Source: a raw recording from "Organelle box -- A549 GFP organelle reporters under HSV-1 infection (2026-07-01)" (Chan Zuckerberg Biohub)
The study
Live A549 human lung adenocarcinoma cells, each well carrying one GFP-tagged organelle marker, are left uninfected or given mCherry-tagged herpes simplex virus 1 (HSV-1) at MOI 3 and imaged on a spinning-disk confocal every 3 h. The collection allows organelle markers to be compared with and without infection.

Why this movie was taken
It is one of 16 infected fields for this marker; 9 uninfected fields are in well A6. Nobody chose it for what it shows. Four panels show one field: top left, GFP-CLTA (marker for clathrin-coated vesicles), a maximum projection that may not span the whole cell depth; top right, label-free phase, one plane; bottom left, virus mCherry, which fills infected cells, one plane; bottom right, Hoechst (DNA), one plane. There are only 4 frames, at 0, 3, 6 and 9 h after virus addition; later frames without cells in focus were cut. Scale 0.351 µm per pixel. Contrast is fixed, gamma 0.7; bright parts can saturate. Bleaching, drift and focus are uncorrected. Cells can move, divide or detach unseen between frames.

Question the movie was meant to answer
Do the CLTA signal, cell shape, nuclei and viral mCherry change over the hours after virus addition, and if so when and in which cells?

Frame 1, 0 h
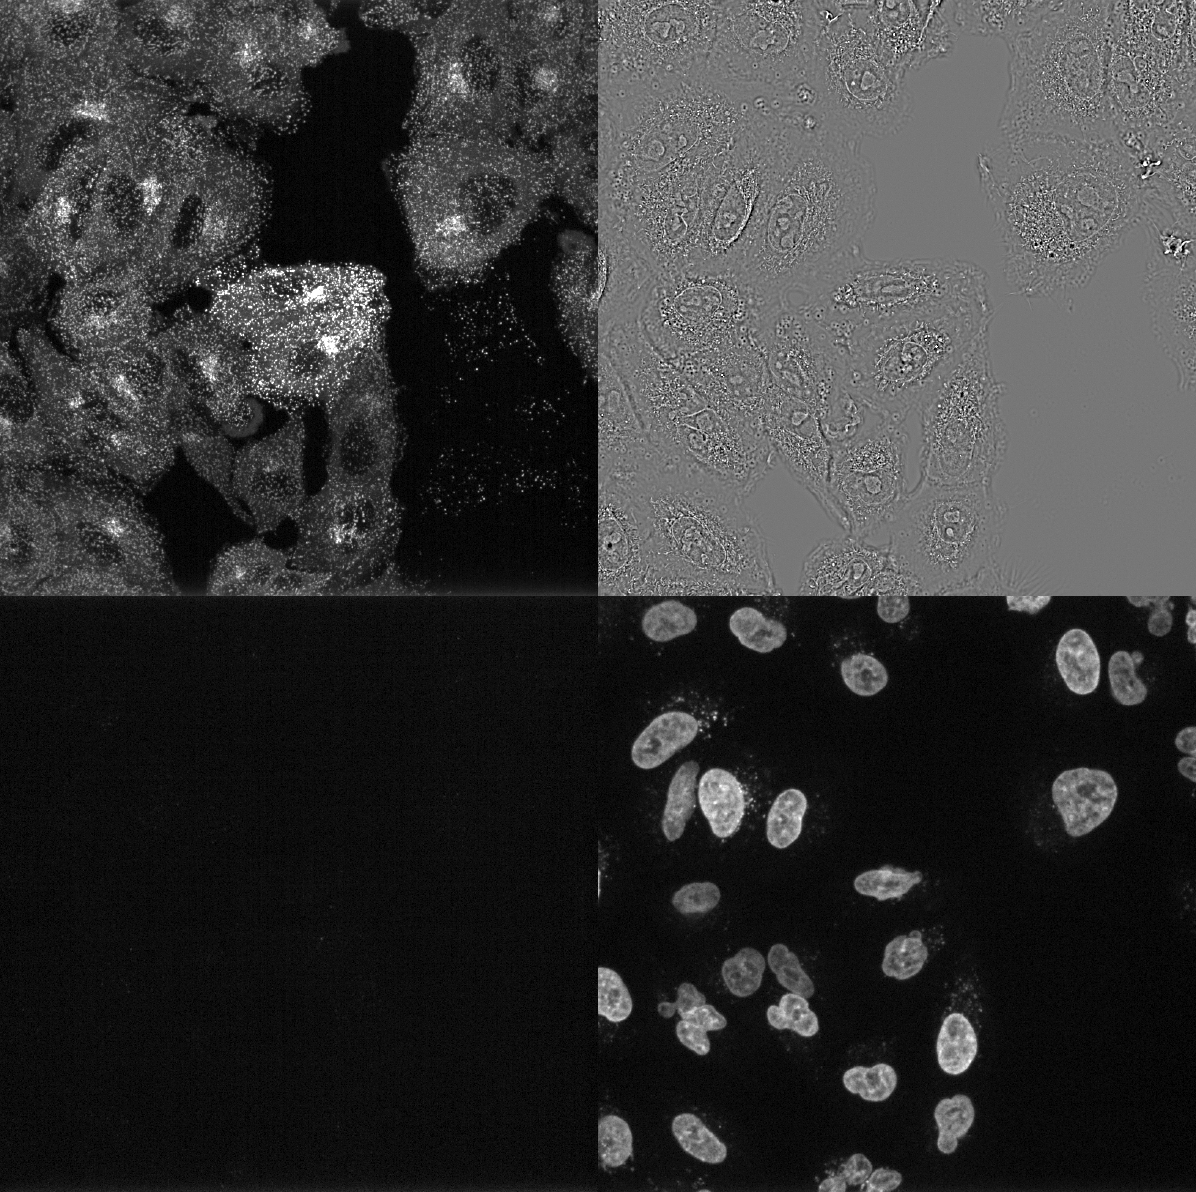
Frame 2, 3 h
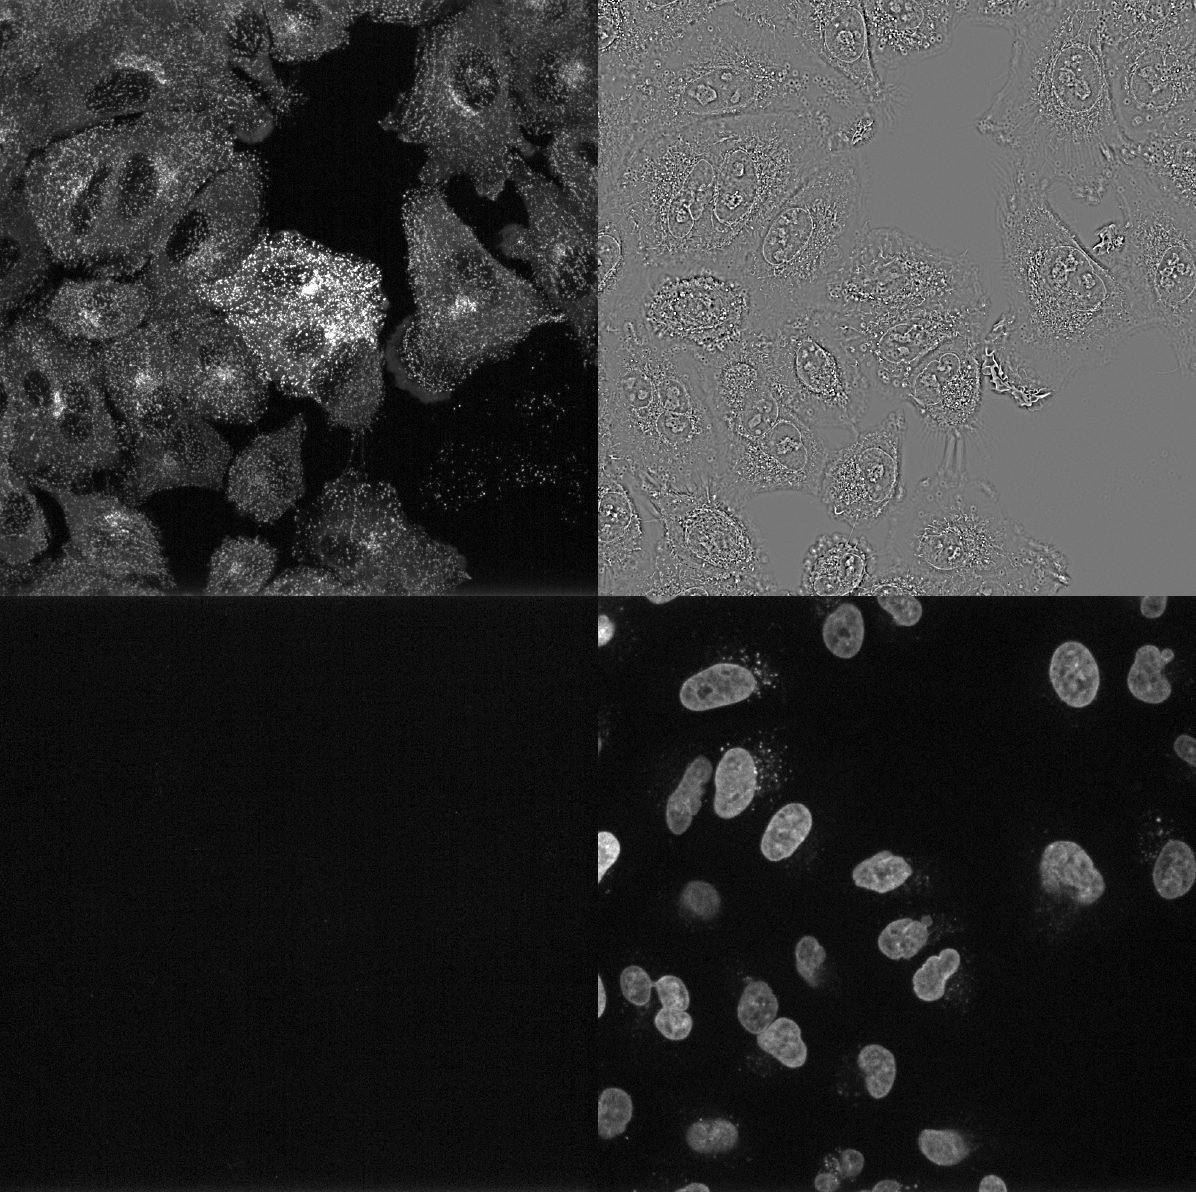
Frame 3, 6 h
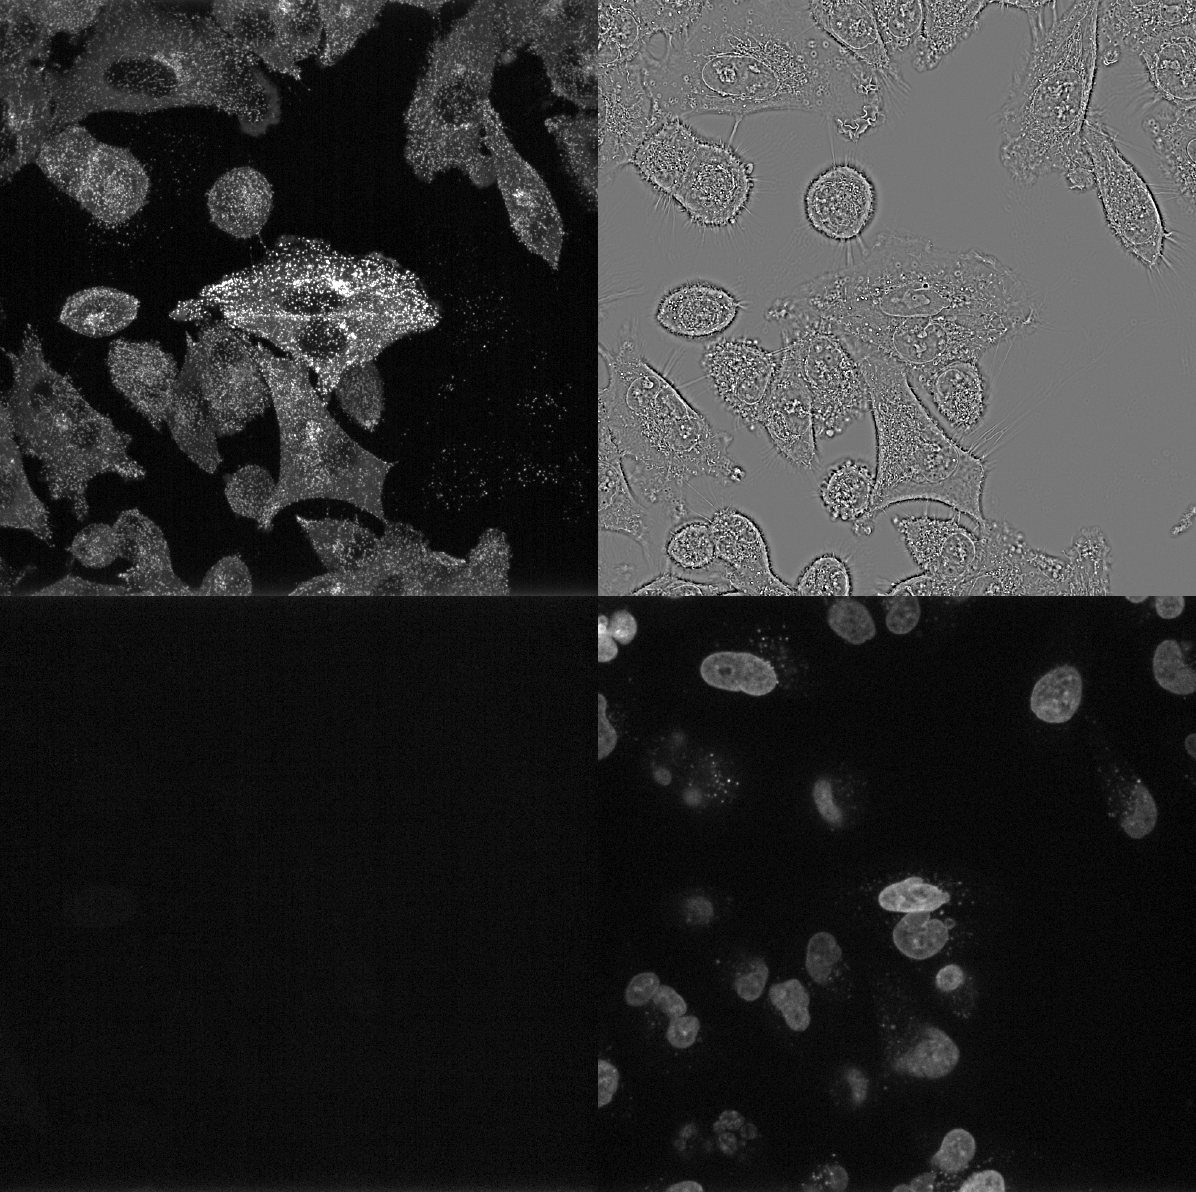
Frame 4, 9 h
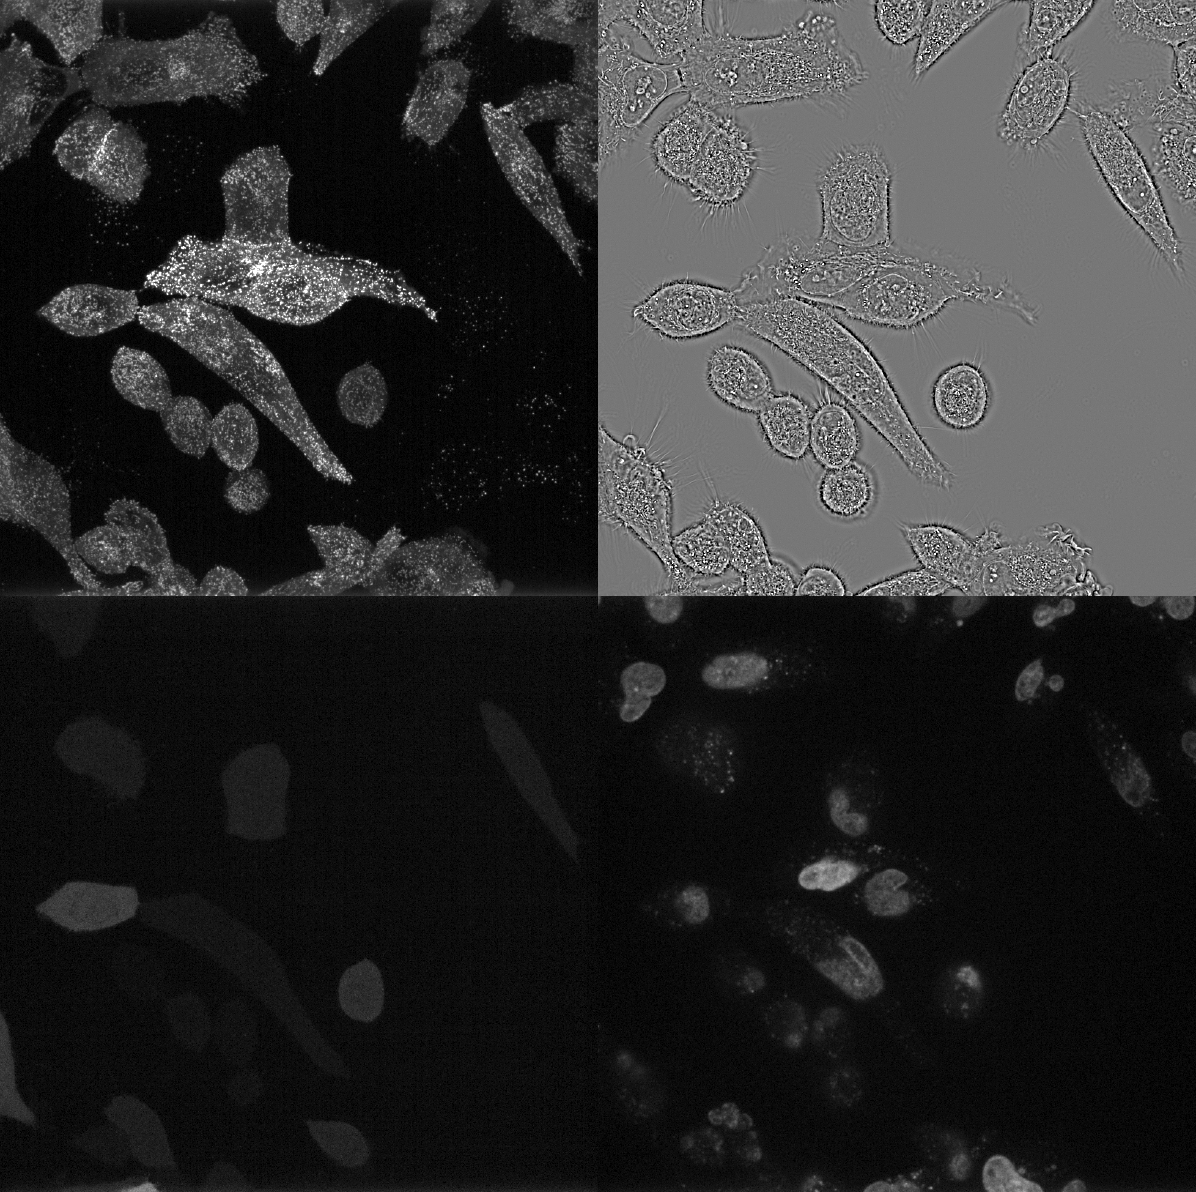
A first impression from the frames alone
CLTA puncta on cell-free ground hold position for 9 h and survive a cell crawling over them. Frames show puncta in cell-free patches from 0 h; per the notes, about three quarters of one patch holds position to 9 h, and some survive after the triangular cell advances over them and withdraws. Coats on living membrane normally turn over in about a minute, so these are unlikely to be cycling coats. They are probably footprints of earlier cells, such as ripped-off adhesive clathrin plaques or migration remnants that a crossing cell neither clears nor reclaims. They precede any viral effect. Fluorescent debris stuck to the substrate is not excluded.

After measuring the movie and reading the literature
Clathrin-tagged spots stay on apparently bare ground
In one field, 100 of 120 spots carrying a GFP-tagged clathrin protein stayed in place for 9 hours on ground with no visible cell, and after a cell covered and left neighbouring spots, 36 of 85 were still there, dimmer.

What could not be tested comes first. No stain, bleaching or GFP-free well is available, crossing was usable only once, and uninfected cells rarely retract. The nature of the spots, and why some vanish, is therefore inference.

What is seen: GFP-CLTA spots lie in about five clusters on ground where phase and diffuse GFP reveal no cell. They are present at 0 h, so infection did not make these. After correcting a 5-6 px stage shift, 100 of 120 uncrossed spots are still in place at 9 h, against 5-8% by chance. Coated pits on living cells last 30-60 s, so these are not ordinary cycling pits. They show no Hoechst or mCherry.

A cell covered one region at 3 h and had left by 6 h; its path between frames is unseen. GFP contrast at the old positions exceeds displaced positions while covered, clearly for later survivors but barely for spots later lost. Afterwards 36 of 85 spots remain, against 5% by chance and at most 11%. This comes from the upper patch; the small second cluster keeps 1 of 9, no better than chance. Survivors dim to 0.64, uncrossed spots to 0.90. So some survive, but the first reader's claim that the cell neither clears nor reclaims them fails. Nor is clearing shown: three of six upper spots still bare at 3 h were also gone, and newly exposed spots on bare ground kept only 17/30, 10/27 and 24/63 over 3 h.

Origin: in two other infected fields, newly vacated ground is 4.5 and 9.7 times richer in spots than long-free ground; in the main movie it is not (14.7 against 16.8). Spots do appear where cells withdrew, and 34 of 86 re-match at 9 h. Dense patches at 0 h occur in none of five other movies. Long-free uninfected ground is nearly clean, but vacated uninfected ground is too scarce to judge.

Could the data format produce this? The maximum projection cannot create fixed spots on empty ground, but it hides depth: signal 'under' the cell could partly be that cell's own coats. Resizing, gamma and 8-bit display limit brightness ratios, and the detector also finds negative peaks; positions re-matching against shifted nulls do not depend on that. Three-hour sampling hides the crossing.

Best reading: anchored, CLTA-bearing remnants of departed cells; shed GFP debris is the main rival. PMC10431708 already shows anchored tracks partly removed by later cells using clathrin. What is left as new is CLTA signal itself lasting hours without a visible cell, seen densely in one field.

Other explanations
1. GFP aggregates or cell debris stuck to glass (about 17%). For: point-like, immobile, slowly fading; no stain tells it from a remnant. Against: clusters have roughly cell-sized outlines, and in two infected fields spots are 4.5 and 9.7 times denser on newly vacated ground.
2. Very thin living cell sheet with active coats (about 4%). Against: no diffuse GFP above empty gaps where lamellae read 21-47, and fixed positions. A sheet below detection remains possible.
3. Chance matches, drift or camera pattern (under 1%). Against: 78-92% match against 5-8% null, and the pattern moves with the stage shift.
4. The covering cell builds its own coats on the old sites. The projection has no depth, so signal at old positions under the cell could be the old spots, new coats, or both. Not excluded.
5. Viral effect. The patches exist at 0 h, so infection did not make those. Whether infection adds more is untested because uninfected cells rarely retract.
6. Dimming by bleaching or focus. Uncrossed spots dim to 0.90 at 6 h in the same frames, so this does not easily give 0.64, but local focus is uncorrected.

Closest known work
Nearest, opened: PMC10431708. Fibroblasts leave αvβ5-anchored membrane tracks on glass, stable for days; cancer cells crawling over them form clathrin structures on them and progressively remove portions. Same: anchored remnants, long life, partial loss beneath a later cell. Differs: there clathrin/AP-2 is followed in the later cell and the tracks are tubular networks; here the remnants themselves carry GFP-CLTA and are point-like, in A549 cultures. What is left as new is only CLTA signal lasting hours without a visible cell.
PMC10920918 (opened): retraction fibres break off as footprints, with hardly any AP2; clathrin leaves adhesions outside the rounded mitotic cell body. Differs: here CLTA signal persists.
PMC2731173 (opened): coated pits 30-60 s; plaques longer lived, under living cells.
PMC5511353 (opened), PMC13522860 (opened), PMC10225744 (opened): plaques and reticular adhesions; the passages searched report none left on bare ground. Not read in full.
PMC11473597, PMC9786993 (abstracts only): migrasomes on retraction fibres.

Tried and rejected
Thin lamella: not detected. Camera pattern: rejected by the stage shift. Hoechst or mCherry bleed-through: not seen. Crossing leaves spots untouched: rejected. Crossing clears them: not established, since spots on bare ground are also lost. Survival against distance from the cell edge: no clear trend; by x position it is higher in the middle (27/51) than at the two sides (9/36), unexplained. Enrichment on vacated ground: absent in the main movie, present in two others. Uninfected deposition: too little area. Repeat crossing: 0 of 4 candidates. Not run: robustness to other detection thresholds, and saturation measured at each spot.

